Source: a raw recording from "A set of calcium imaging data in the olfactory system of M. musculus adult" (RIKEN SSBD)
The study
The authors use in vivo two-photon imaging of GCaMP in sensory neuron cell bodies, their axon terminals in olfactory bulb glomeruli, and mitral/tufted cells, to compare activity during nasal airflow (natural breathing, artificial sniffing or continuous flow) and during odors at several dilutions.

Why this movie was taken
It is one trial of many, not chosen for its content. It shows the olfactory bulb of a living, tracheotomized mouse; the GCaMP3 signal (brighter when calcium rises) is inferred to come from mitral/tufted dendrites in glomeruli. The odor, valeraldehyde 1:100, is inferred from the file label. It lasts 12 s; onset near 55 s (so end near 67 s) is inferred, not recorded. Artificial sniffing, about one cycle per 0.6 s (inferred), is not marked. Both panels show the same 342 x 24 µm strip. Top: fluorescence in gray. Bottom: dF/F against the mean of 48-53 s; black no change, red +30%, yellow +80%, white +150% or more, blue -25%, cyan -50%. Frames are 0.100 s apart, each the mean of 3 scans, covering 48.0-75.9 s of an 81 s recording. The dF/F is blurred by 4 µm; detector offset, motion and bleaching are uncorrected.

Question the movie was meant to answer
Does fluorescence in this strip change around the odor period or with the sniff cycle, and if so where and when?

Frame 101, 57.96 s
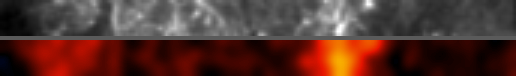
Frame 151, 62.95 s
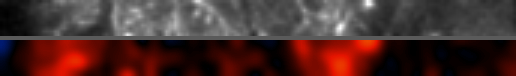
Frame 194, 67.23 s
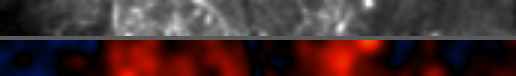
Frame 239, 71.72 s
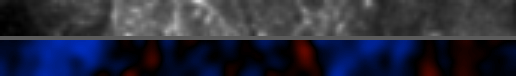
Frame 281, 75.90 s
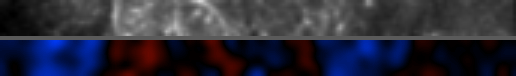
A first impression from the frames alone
Post-odor calcium deficit with a reduced rhythm, which may already have been building during the odor. Seen: the tufts fall below their pre-odor mean within about 0.5 s of the last odor-period beat (about -15% by 67.6 s, about -20% near 68.8 s). They stay low to the end with small beats, while the adjacent bright glomerulus keeps cycling. My summary records a 10-14% deficit in all four trials. Inference: the deficit appears almost at once, so it was probably already present under the odor response. Part of the apparent adaptation could then be a growing negative offset rather than loss of excitation. Receptor-neuron adaptation, presynaptic or periglomerular inhibition, or light absorption by activity-dilated vessels could each produce it. The glomerulus that responded most has the smaller deficit, so the deficit does not simply scale with response size.

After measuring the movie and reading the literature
Activity dips below baseline after odor ends
In four of four repeats in one mouse imaging field, when a 12-second odor stops, one odor-excited relay station in the smell center drops about 12% below its earlier resting signal within about a second, and its beat with each artificial sniff shrinks by about 40%; its neighbors change less.

No blank trial, receptor-terminal recording or calcium-insensitive channel exists here, so what follows is a confirmed observation with an untested cause, in one glomerulus of one field over four trials.

Sniffing clean air already drives a rhythm of about 1.67 Hz in the left, dim glomerulus and in its bright neighbor. Valeraldehyde excites the left glomerulus, and the response declines by just over half during the odor. When the odor ends, its signal passes below the pre-odor range at 67.43 s and stays 10-14% low to the end of the excerpt. Its mean is below every pre-odor window in 24 of 24 post-odor windows across four of four trials, and so is the size of its beat. The deficit follows the outline of the glomerulus. The most strongly excited glomerulus, further right, changes by -6 to +2%: spared in one trial, clearly low in the main movie.

Sideways movement is too small to produce this. Averaging and blur act alike before and after. Focus change was not testable, though a step at odor end in four trials argues against it.

The informative feature is the rhythm. The left beat falls to 0.57-0.62 of its pre-odor size, against averages of 0.83 and 0.80 in the other two glomeruli. Its phase shifts in odor and returns to near its clean-air value in three of four trials, less exactly in the main movie. Across regions and trials, lower mean goes with smaller beat. This fits a reduction in the sniff-driven input that forms part of baseline, my preferred reading (inference). Lasting inhibition in the bulb is the main rival; if presynaptic, it would look the same. Several results speak against a simple story: the other glomeruli lose some beat too, the far-left margin darkens by 7-8% in two trials, and an unknown detector offset keeps vessel absorption possible.

The reader also inferred that the deficit was building during the odor and explains part of the adaptation. This is allowed, not shown. The deficit appears as fast as the calcium signal decays. The right-hand glomerulus adapts by 39% in a trial where it shows no deficit, so adaptation does not require it; the left one adapts slightly more, as an offset would predict.

Post-odor suppression of odor-excited mitral/tufted glomeruli is already in print (PMC13066794), and so is suppression with reduced glutamate input (PMC8059884). What remains is the concurrent loss of the sniff beat, not found in the passages I read. The probable source paper could not be opened.

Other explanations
1. Inhibition within the bulb outlasting the odor (periglomerular, presynaptic GABA-B, granule cell), or intrinsic after-hyperpolarization of M/T cells. For: same timing; PMC13066794 favors circuit and intrinsic causes for suppression of ON-responding glomeruli after odor. Against: the most excited glomerulus has the smaller deficit in 4 of 4 trials, so it does not scale with response. About 0.30; presynaptic inhibition also cuts input and overlaps the leading explanation.

2. Light absorption by dilated vessels. For: it would persist for seconds, follow activity, and lower mean and beat together; the 7-8% fall in the far-left margin in 2 of 4 trials and a dip in C in main fit it. Against: it should scale mean and beat alike, but the beat falls to 0.60 and the mean to about 0.88; it appears as fast as the signal decays; it is smaller where activity was greatest. Not excluded: with the gray panel's black level the mean ratio is about 0.76-0.80, and relative to B's 0.83 the L-specific beat ratio is about 0.72. About 0.10.

3. Drift or focus change. For: small focus changes occur (a new bright spot near x=135 in 21 and 23), and axial shift was not testable. Against: lateral drift too small; step at odor end in 4 of 4 trials. About 0.05.

4. Bleaching or a global fall in airflow. For: the beat is lower in B and C on average. Against: the mean step is largely confined to L, and L's beat loss exceeds B's in 4 of 4. About 0.05 as main cause; a shared component is likely.

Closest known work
NEAREST: PMC13066794 (opened; iScience 2026). M/T dendrite GCaMP6f in hundreds of mouse glomeruli, 5 s odors (1 s in one set). ON and OFF responses are anticorrelated, partly because ON-responding glomeruli are suppressed after odor; odor information persists for many seconds. Same: odor-excited M/T glomeruli suppressed after odor for seconds. Left as new here: the sniff-locked beat falls with the mean in one glomerulus; I did not find that in the passages I read.

PMC8059884 (opened): glutamate and calcium imaged together; M/T suppression usually accompanies reduced glutamate input. Its suppression window ends 0.5 s after odor.

PMC4585128 (opened): 30 s odor reduces later glomerular responses for minutes; the title attributes it to reduced peripheral input. Measures test responses against frames just before each stimulus, not a baseline deficit.

PMC6597857 (opened): artificial inhalation; M/T suppression rare, dependent on baseline activity. No post-odor deficit in the passages read.

PMC3578271 (opened): OFF and inhibited juxtaglomerular cells.

PMC7378796 (opened): baseline sniff-locking of OSN and M/T calcium; cites Iwata 2017.

PMC11908152 (opened): suppression of M/T glomeruli grows with excitation across concentrations.

PMC4863144, PMC8127944, PMC4219419 (opened): nothing relevant found.

PMC7335155 (abstract only): antagonism in OSNs.

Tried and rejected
Lateral drift as cause: rejected by registration and shifted-image simulation. Saturation and repeated frames: none of note. Fitting the offset decay to tell whether the deficit precedes odor end: not decisive, since tau is 0.13-0.40 s and the fitted onset trades off with it. Beat-versus-mean plots as a test for a hidden negative term: not decisive. Gray-panel values for absolute loss: not trusted, black level unknown. My first draft called the deficit absent in the strongest responder; per-window counts show it in main (6 of 6) and in part in 21 and 25, so that was withdrawn.

